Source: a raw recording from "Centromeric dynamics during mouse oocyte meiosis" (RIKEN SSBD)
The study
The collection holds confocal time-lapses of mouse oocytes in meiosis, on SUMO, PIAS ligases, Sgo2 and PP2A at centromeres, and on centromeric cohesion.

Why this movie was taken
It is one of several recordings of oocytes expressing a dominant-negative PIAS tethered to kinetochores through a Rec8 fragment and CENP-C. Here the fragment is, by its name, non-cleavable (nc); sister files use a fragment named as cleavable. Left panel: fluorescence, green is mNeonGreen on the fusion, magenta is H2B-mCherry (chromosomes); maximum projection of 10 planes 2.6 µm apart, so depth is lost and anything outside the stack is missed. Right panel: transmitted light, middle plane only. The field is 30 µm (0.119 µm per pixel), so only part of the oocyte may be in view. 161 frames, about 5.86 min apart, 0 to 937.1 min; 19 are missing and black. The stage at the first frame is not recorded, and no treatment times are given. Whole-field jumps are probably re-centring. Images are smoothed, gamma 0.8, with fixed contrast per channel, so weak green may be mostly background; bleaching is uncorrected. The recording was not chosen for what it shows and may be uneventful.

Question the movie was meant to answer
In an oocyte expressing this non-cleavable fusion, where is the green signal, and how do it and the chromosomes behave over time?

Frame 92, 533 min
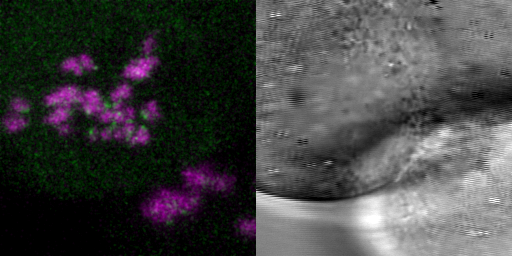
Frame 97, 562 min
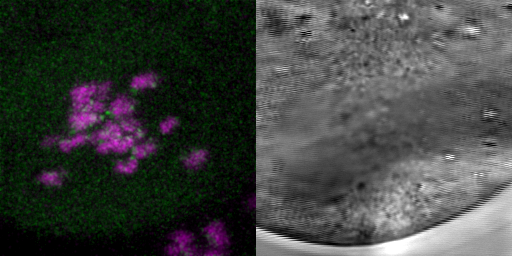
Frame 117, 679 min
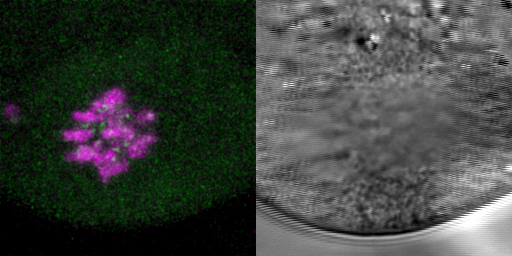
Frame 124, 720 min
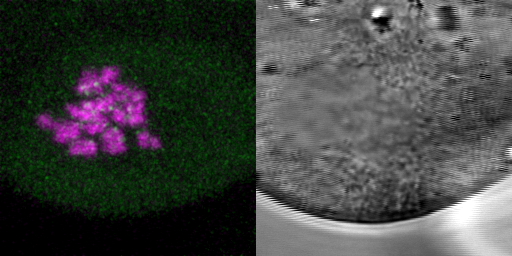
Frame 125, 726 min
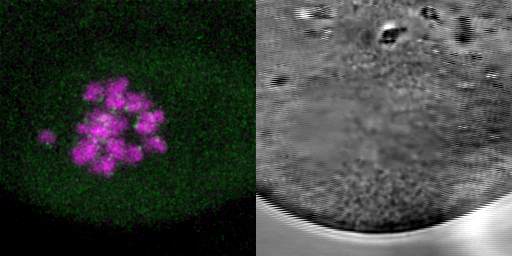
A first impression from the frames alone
The egg never holds a meiosis II plate, and one small chromosome body stays far out to the end. Seen: from 533 to 937 min chromosomes gather, but bodies keep leaving or failing to join the group. One body remains about 13 µm out from 826 to 937 min. Known: mouse eggs normally settle on a stable metaphase II plate well before 8.6 h after homolog separation. Inference: pull toward one pole without balanced opposition, either on a dyad that is not bioriented or on a lone chromatid. The earlier comparison (bodies clear of the group in 57–67% of meiosis II frames in three non-cleavable oocytes, 4–10% in two cleavable ones) points to the fusion staying on, but few oocytes were compared and a control without mutant PIAS is missing.

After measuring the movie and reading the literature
Lone half-chromosomes drift poleward in altered mouse eggs
In three of three filmed mouse eggs carrying a SUMO-blocking protein on a link meant not to be cut, small chromosome bodies lay well away from the main group for hours, probably because the two halves of some chromosomes came apart too early.

What cannot be settled comes first. Nobody counted centromeres in these bodies, microtubules are not visible, the movie is a projection of planes 2.6 µm apart, and there is no tether without mutant PIAS. The one available check of the cause, whether green stays longer on non-cleavable oocytes, did not separate the groups.

What is seen is simpler. After meiosis I the egg's chromosomes normally settle on a plate as joined sister pairs. In this egg at least one body lies 1 µm or more clear of the group in 44 of 54 frames between 3 and 10 h after homolog separation, and in 42 of 54 under three other contour settings. The bodies lie inside the egg, in the clear spindle zone, and mainly along the spindle direction. Both other non-cleavable oocytes do the same (48/57 and 40/60 frames), making 3 of 3. Neither usable cleavable oocyte does at the standard contour (1/48 and 0/37). Two results weaken the split: a third cleavable movie is scattered in 5 of 6 frames, though it ends early in meiosis II, and stricter contours raise one cleavable oocyte to 18/48 at a 1 µm gap and 8/48 at 2 µm.

The first reader's stronger wording fails. The group is about as compact as in a cleavable oocyte and around frames 134-137 almost nothing is detached. The body said to stay 13 µm out is scored in 14 of 18 frames and is always cut by the field edge.

Bodies at least 2 µm clear have about half the area and signal of those close to the group. Single chromatids fit: with one kinetochore they cannot be held at the equator (established knowledge). But a body between imaged planes would also look small, and a contour beside the group may be enlarged. My earlier contrast between left and right bodies did not survive at a 2 µm gap. I put lone chromatids at 75% for at least some far bodies, and persistent mutant PIAS as cause at 65%. Projection and per-movie contrast could distort sizes and distances; they could not create detached bodies in three eggs.

The result is expected. The file prefix and topic point to Ding et al. 2018, not readable here; a later paper credits it with showing that PIAS and the SUMO pathway keep pericentromeric cohesin after anaphase I. The nearest paper opened tracked scattering single chromatids in live eggs after REC8 degradation. Only the frame counts and positions in these three eggs are left as new.

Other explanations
1. Intact dyads that fail to biorient (kinetochore or error-correction fault). For: bodies near the group and several early ones (frames 96-98) are dyad-sized. Against: bodies at least 2 µm clear are about half that. About 20% as the main cause; a mixture is likely.
2. The uncut CENP-C tether itself, rather than mutant PIAS. Untestable: no tether-only control. About 20%.
3. Chromatids or fragments from a faulty anaphase I. For: bodies lie scattered off the polar-body chromosome set at about 480-500 min. About 10%, and would also give lone chromatids.
4. Projection or polar-body signal. Cannot explain bodies inside the egg's spindle zone in three eggs, but can distort sizes and distances. Under 3% for presence.
5. Culture or light damage. Cleavable L43 and L36 filmed alike stay largely compact to the end. About 5%.

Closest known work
Nearest opened: PMC12618256 (passages). REC8 degradation in live mouse eggs gives up to four single chromatids and their scattering in metaphase II, tracked in 3D. Same behaviour, proven better; the trigger differs (direct REC8 loss, not PIAS).
PMC12436617 (passages): single sisters in meiosis II when separase stays active after anaphase I; cites the probable source for PIAS.
PMC5612927 (passages): Mps1 inhibition impairs Sgo2; single sisters in spreads of 82% of oocytes; fixed material.
PMC8629431 (passages): removal of centromeric REC8 gives single chromatids after meiosis I.
PMC8013787 (passages): normal arrested oocytes show 20 dyads.
Probable source, Ding et al. 2018: not opened.
Left as new: only frame counts and positions of the outliers in three eggs with this construct.

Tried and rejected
Left-right size contrast in this egg: significant at a 0.3 or 1 µm gap but gone at 2 µm (P = 0.43), so replaced by distance. Plate shape as the defect: this egg does not differ from cleavable L43. Size across movies: confounded by contrast and by cleavable L27. Retained green as proof of an uncut tether: groups overlap. Cleavable L27 as a control: ends too early, and goes against the split if counted. One-sided bias as a rule: not shared.

